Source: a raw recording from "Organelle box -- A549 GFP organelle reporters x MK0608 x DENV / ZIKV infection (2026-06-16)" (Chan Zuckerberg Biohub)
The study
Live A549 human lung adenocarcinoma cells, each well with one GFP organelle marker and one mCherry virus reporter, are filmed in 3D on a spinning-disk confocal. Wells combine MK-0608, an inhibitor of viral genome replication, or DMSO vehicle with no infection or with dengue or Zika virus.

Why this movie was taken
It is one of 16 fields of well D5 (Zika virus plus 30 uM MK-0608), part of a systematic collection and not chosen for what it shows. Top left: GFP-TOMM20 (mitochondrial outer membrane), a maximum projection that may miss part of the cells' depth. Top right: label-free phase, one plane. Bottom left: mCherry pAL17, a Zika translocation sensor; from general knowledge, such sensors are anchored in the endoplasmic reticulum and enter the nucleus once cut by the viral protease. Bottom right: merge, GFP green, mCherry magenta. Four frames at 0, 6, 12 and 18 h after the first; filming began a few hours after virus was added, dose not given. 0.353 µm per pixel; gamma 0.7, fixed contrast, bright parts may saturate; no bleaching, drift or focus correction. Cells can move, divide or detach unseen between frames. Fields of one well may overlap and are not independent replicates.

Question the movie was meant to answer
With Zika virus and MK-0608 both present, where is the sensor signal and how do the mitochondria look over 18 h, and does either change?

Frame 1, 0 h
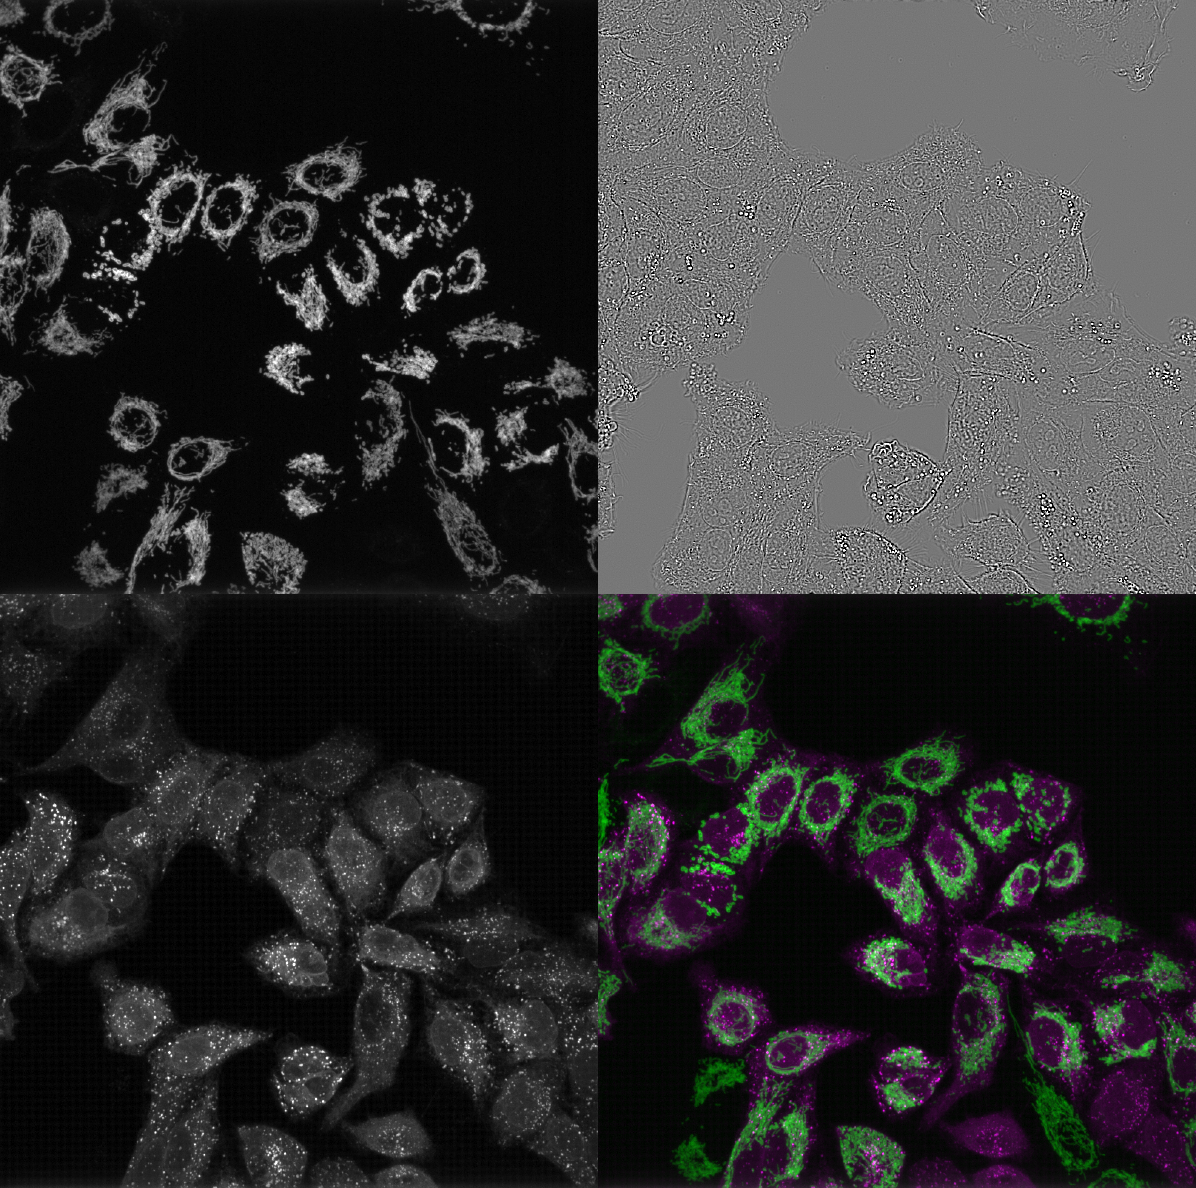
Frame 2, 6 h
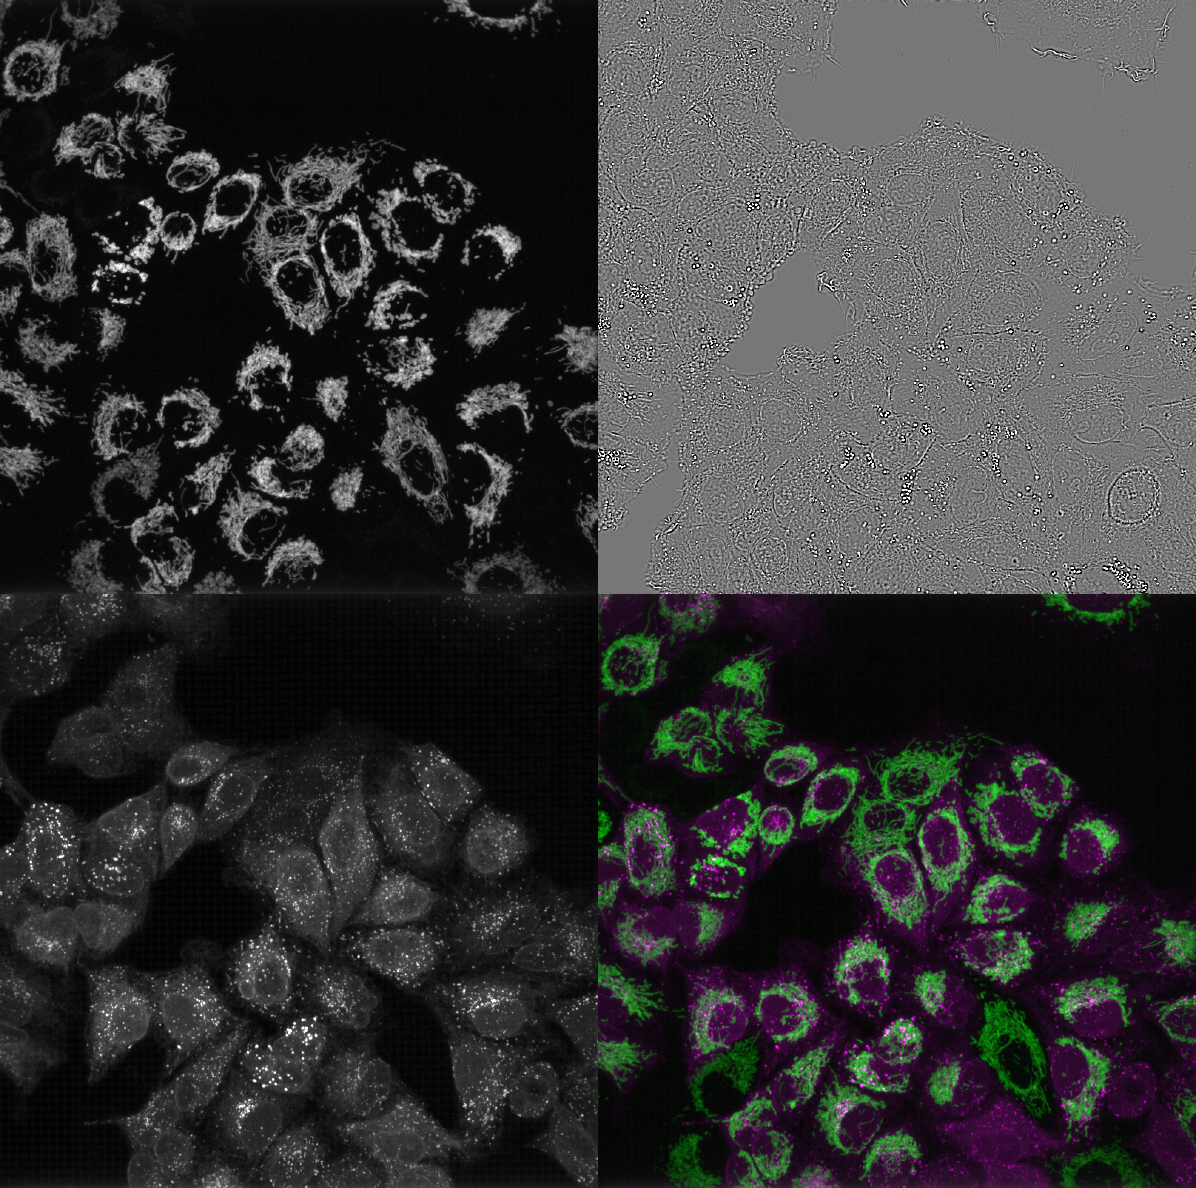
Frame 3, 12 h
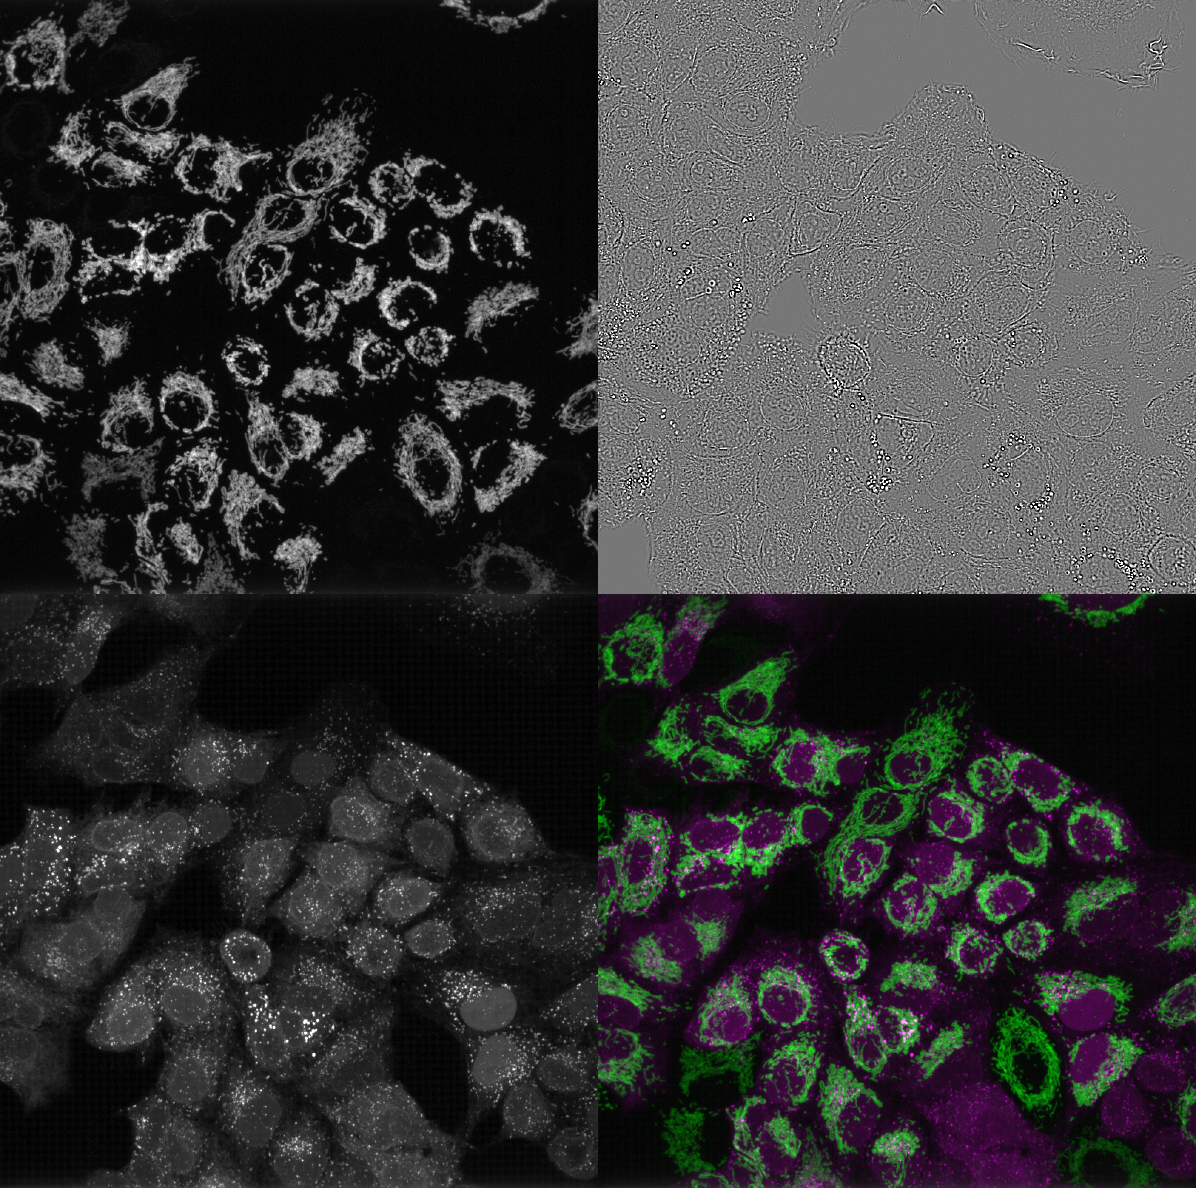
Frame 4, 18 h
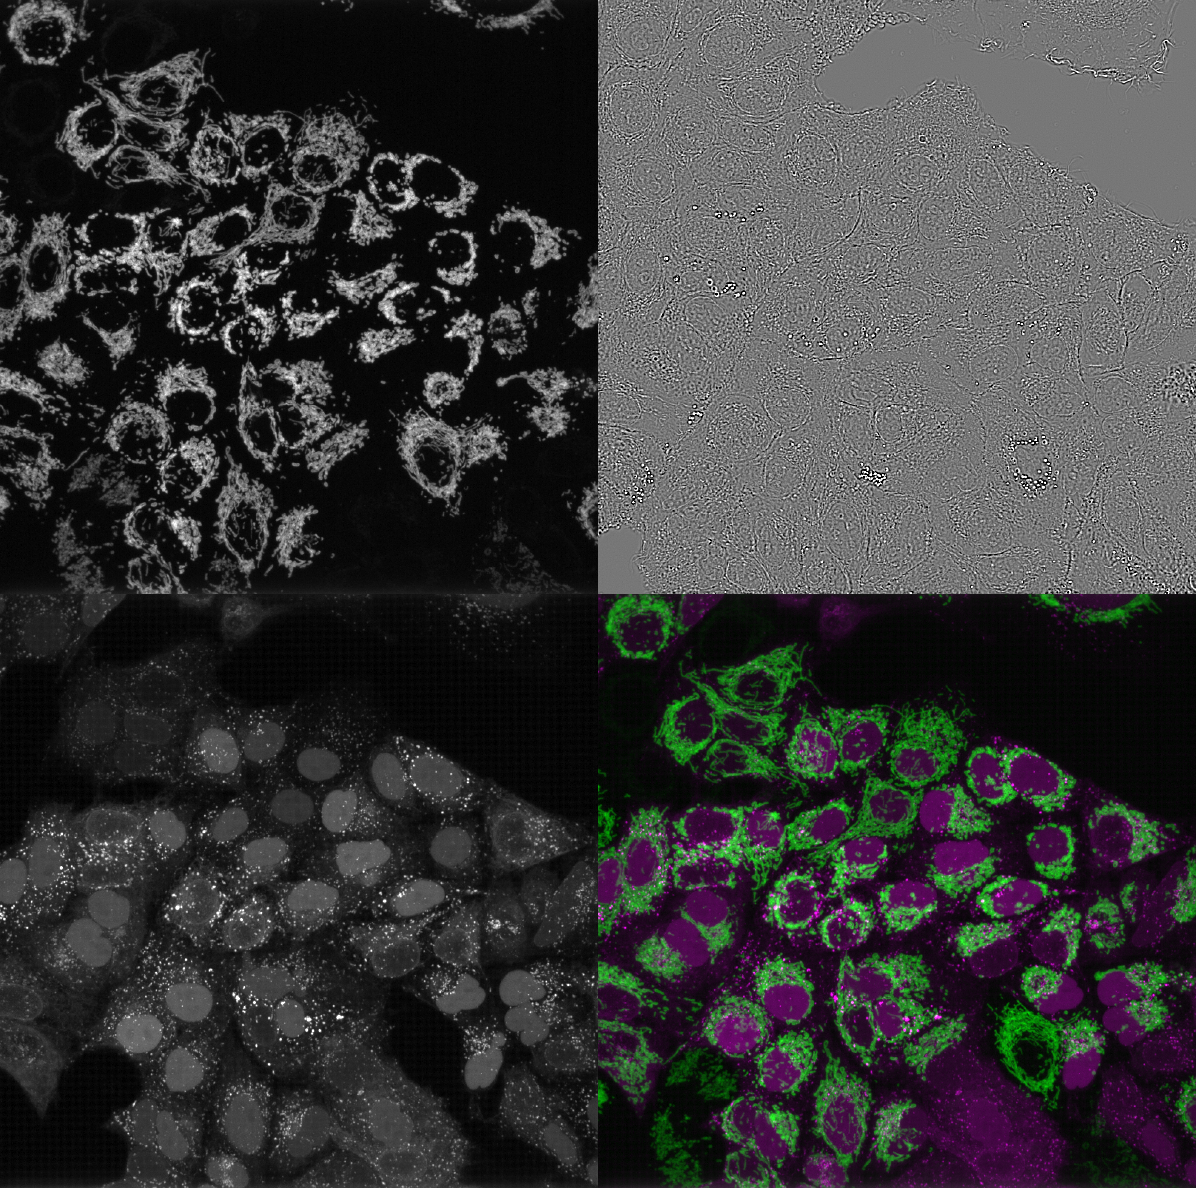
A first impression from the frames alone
Late, widespread nuclear entry of the sensor although MK-0608 is present. A few nuclei are evenly filled at 12 h and about two thirds at 18 h, while cytoplasmic sensor dims. The simultaneous nuclear gain and cytoplasmic loss fits release of an ER-tethered pool better than a general rise in expression. If the signal reports NS2B-NS3 cutting, protease crosses a threshold in many cells within one 6 h interval under a polymerase inhibitor. Incomplete block, slow activation of the nucleoside to its triphosphate, loss of active drug, or slow accumulation from incoming RNA could each cause this. According to the earlier notes, uninfected wells show almost no filled nuclei at this time.

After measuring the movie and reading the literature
Zika sensor fills nuclei late despite drug
In one Zika-exposed well given the replication blocker MK-0608, the infection sensor filled the nuclei of 27 of 50 cells in one field and 16 of 49 in another by 18 hours, later than in the single untreated infected field examined, and it filled none of 118 uninfected cells.

What cannot be tested here comes first: there is no measurement of viral RNA or NS3, no non-cleavable sensor, no dose series and one well per condition. Cause and mechanism are therefore inferred.

The late nuclear filling itself is real. At 0 and 6 h the sensor marks nuclear rims, reticular cytoplasm and puncta; by 18 h many nuclei are flat, bright and sharp-edged. Flat nuclei more than twice as bright as nearby cytoplasm number 0/27, 0/32, 4/33 and 27/50 at 0, 6, 12 and 18 h. With a softer cut the last two are 11/33 and 31/50, slightly below the reader's 'two thirds'. An undercounting automatic detector gives 0, 0, 3 and 16. Brightness ratio alone is misleading, exceeding 1.5 in 14/27 nuclei at 0 h, so flatness carries the result, and points were placed unblinded.

Virus exposure is required: 0/118 nuclei are filled at 18 h in three uninfected fields, 80 of them in drug. A second field of the same treated well repeats the change, 0/40 at 12 h and 16/49 at 18 h. Projection, bleaching or display scaling would not make flat nuclei in infected fields only.

Cytoplasmic dimming is weaker than stated. The cytoplasm near nuclei falls from 72 at 6 h to 57 at 18 h, while non-nuclear signal rises in uninfected fields. But in this movie filled and unfilled cells have equal cytoplasm (56 vs 52), unlike the vehicle field (40 vs 92) and the second treated field (59 vs 89). Cells were not tracked.

The vehicle field is the informative comparison. It has 19/42 filled at 12 h, against 4/33 and 0/40 with drug, and its nuclei are brighter at 18 h (median ratio 3.99 against 2.14 and 1.73). The final number is less distinct: 31/43 against 27/50 and 16/49, and automatic counts of 16 against 16 and 14. So nuclei fill later and more dimly, by up to about one frame interval; uneven infection between wells could also do this.

The best explanation is an infection slowed but not stopped. Published EC50 values of the same compound against Zika are 1.3-20 uM, with 1.7 log reduction at 22 uM, although 11 uM nearly abolished antigen. Translation of incoming genomes, slow activation and drug loss cannot be separated, and a threshold is not supported by graded ratios at 6 h sampling.

The record contains no result. The nearest paper opened, FlavER, shows protease-released nuclear reporters with a similar time course. Only the combination with Zika and MK-0608 was not found in print: an expected assay readout of modest interest.

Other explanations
1. Well-to-well difference in infection, no drug effect on timing. For: one well per arm, one vehicle field; the two treated fields share a well. Against: only the consistency of both treated fields. About 0.25 for the lag; it leaves the filling intact.
2. Protease made from incoming RNA alone with replication blocked. For: RNA not measured. Against: steep rise between 12 and 18 h resembling the vehicle field with a lag (inference). About 0.06.
3. Slow drug activation or loss of active drug, as the reason for an incomplete block. For: compatible. Against slow activation: potency was kept when drug was added up to about 10 h after infection, but at 178 uM in Vero. Untested; about 0.15, within the main explanation.
4. Expression rise, drug effect, mitosis, crowding or dying cells. Against: 0/118 uninfected nuclei filled at 18 h, with brighter, not dimmer, cytoplasm. Below 0.03.
5. Leaky nuclear pores or other non-protease entry in infected cells. For: NS2B3 cleavage of nucleoporins is reported (abstract). Against: uncut ER-anchored sensor should not fill the nucleoplasm, though no non-cleavable control exists. About 0.04.
6. A switch-like protease threshold. Against: ratios are graded (IQR 1.41-3.58 at 18 h) and sampling is 6-hourly. Not supported.

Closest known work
PMC9640912 (opened, passages), nearest: FlavER, an ER-anchored NLS reporter released by flavivirus protease. Same: nuclear translocation in living infected cells, none in mock; onset about 8 h and half-maximum about 14 h after dengue infection; inactive dengue protease does not move it; cleaved by Zika protease too. Differs: U2OS, dengue time-lapse, no inhibitor.
PMC4862633 (opened, passages): 7DMA, i.e. MK-0608, against Zika in Vero. Same: virus and drug, dose-dependent incomplete inhibition, time-of-addition. Differs: no live sensor, no A549.
PMC12928577 (opened, passages): MK-0608 active against DENV2 in all cell types tested, including A549. Differs: fixed antigen staining at 24 h.
PMC5697845 (abstract only): Cre-based dengue protease translocation biosensor.
PMC7354628 (abstract only): NS2B3 cleaves nucleoporins; bears on a rival.
Left as new: only the timing of such a sensor with Zika under MK-0608 in A549, from one well.

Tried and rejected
Contrast-only blob detector: marked textured cell bodies in uninfected fields (1-12 per frame), so its counts are unused. Nucleus finder from TOMM20 holes: mixed in gaps between cells and missed obvious filled nuclei; its N/C>1.5 fractions at 18 h (25% and 20% with drug, 36% vehicle, 0-2% uninfected) agree in order only. It also showed no cytoplasmic difference between filled and unfilled cells in the main movie (98 vs 95). Flat-detector: looser setting gave one false positive, B5_2 at 0 h; all other uninfected frames 0. Area above fixed levels after opening: agrees at the higher levels. Changing the flatness cut to 0.18 or 0.26 changed uninfected counts by at most one (only A5_4, B5_8 tested, with main 0 h and D5_12 12 h). N/C without flatness: rejected. Points were unblinded, some near overlapping nuclei are misplaced or misclassified (one bright C5_3 pair scored unfilled), and not every nucleus was marked. Five-movie limit: 14 of 16 treated and 15 of 16 vehicle fields unchecked.

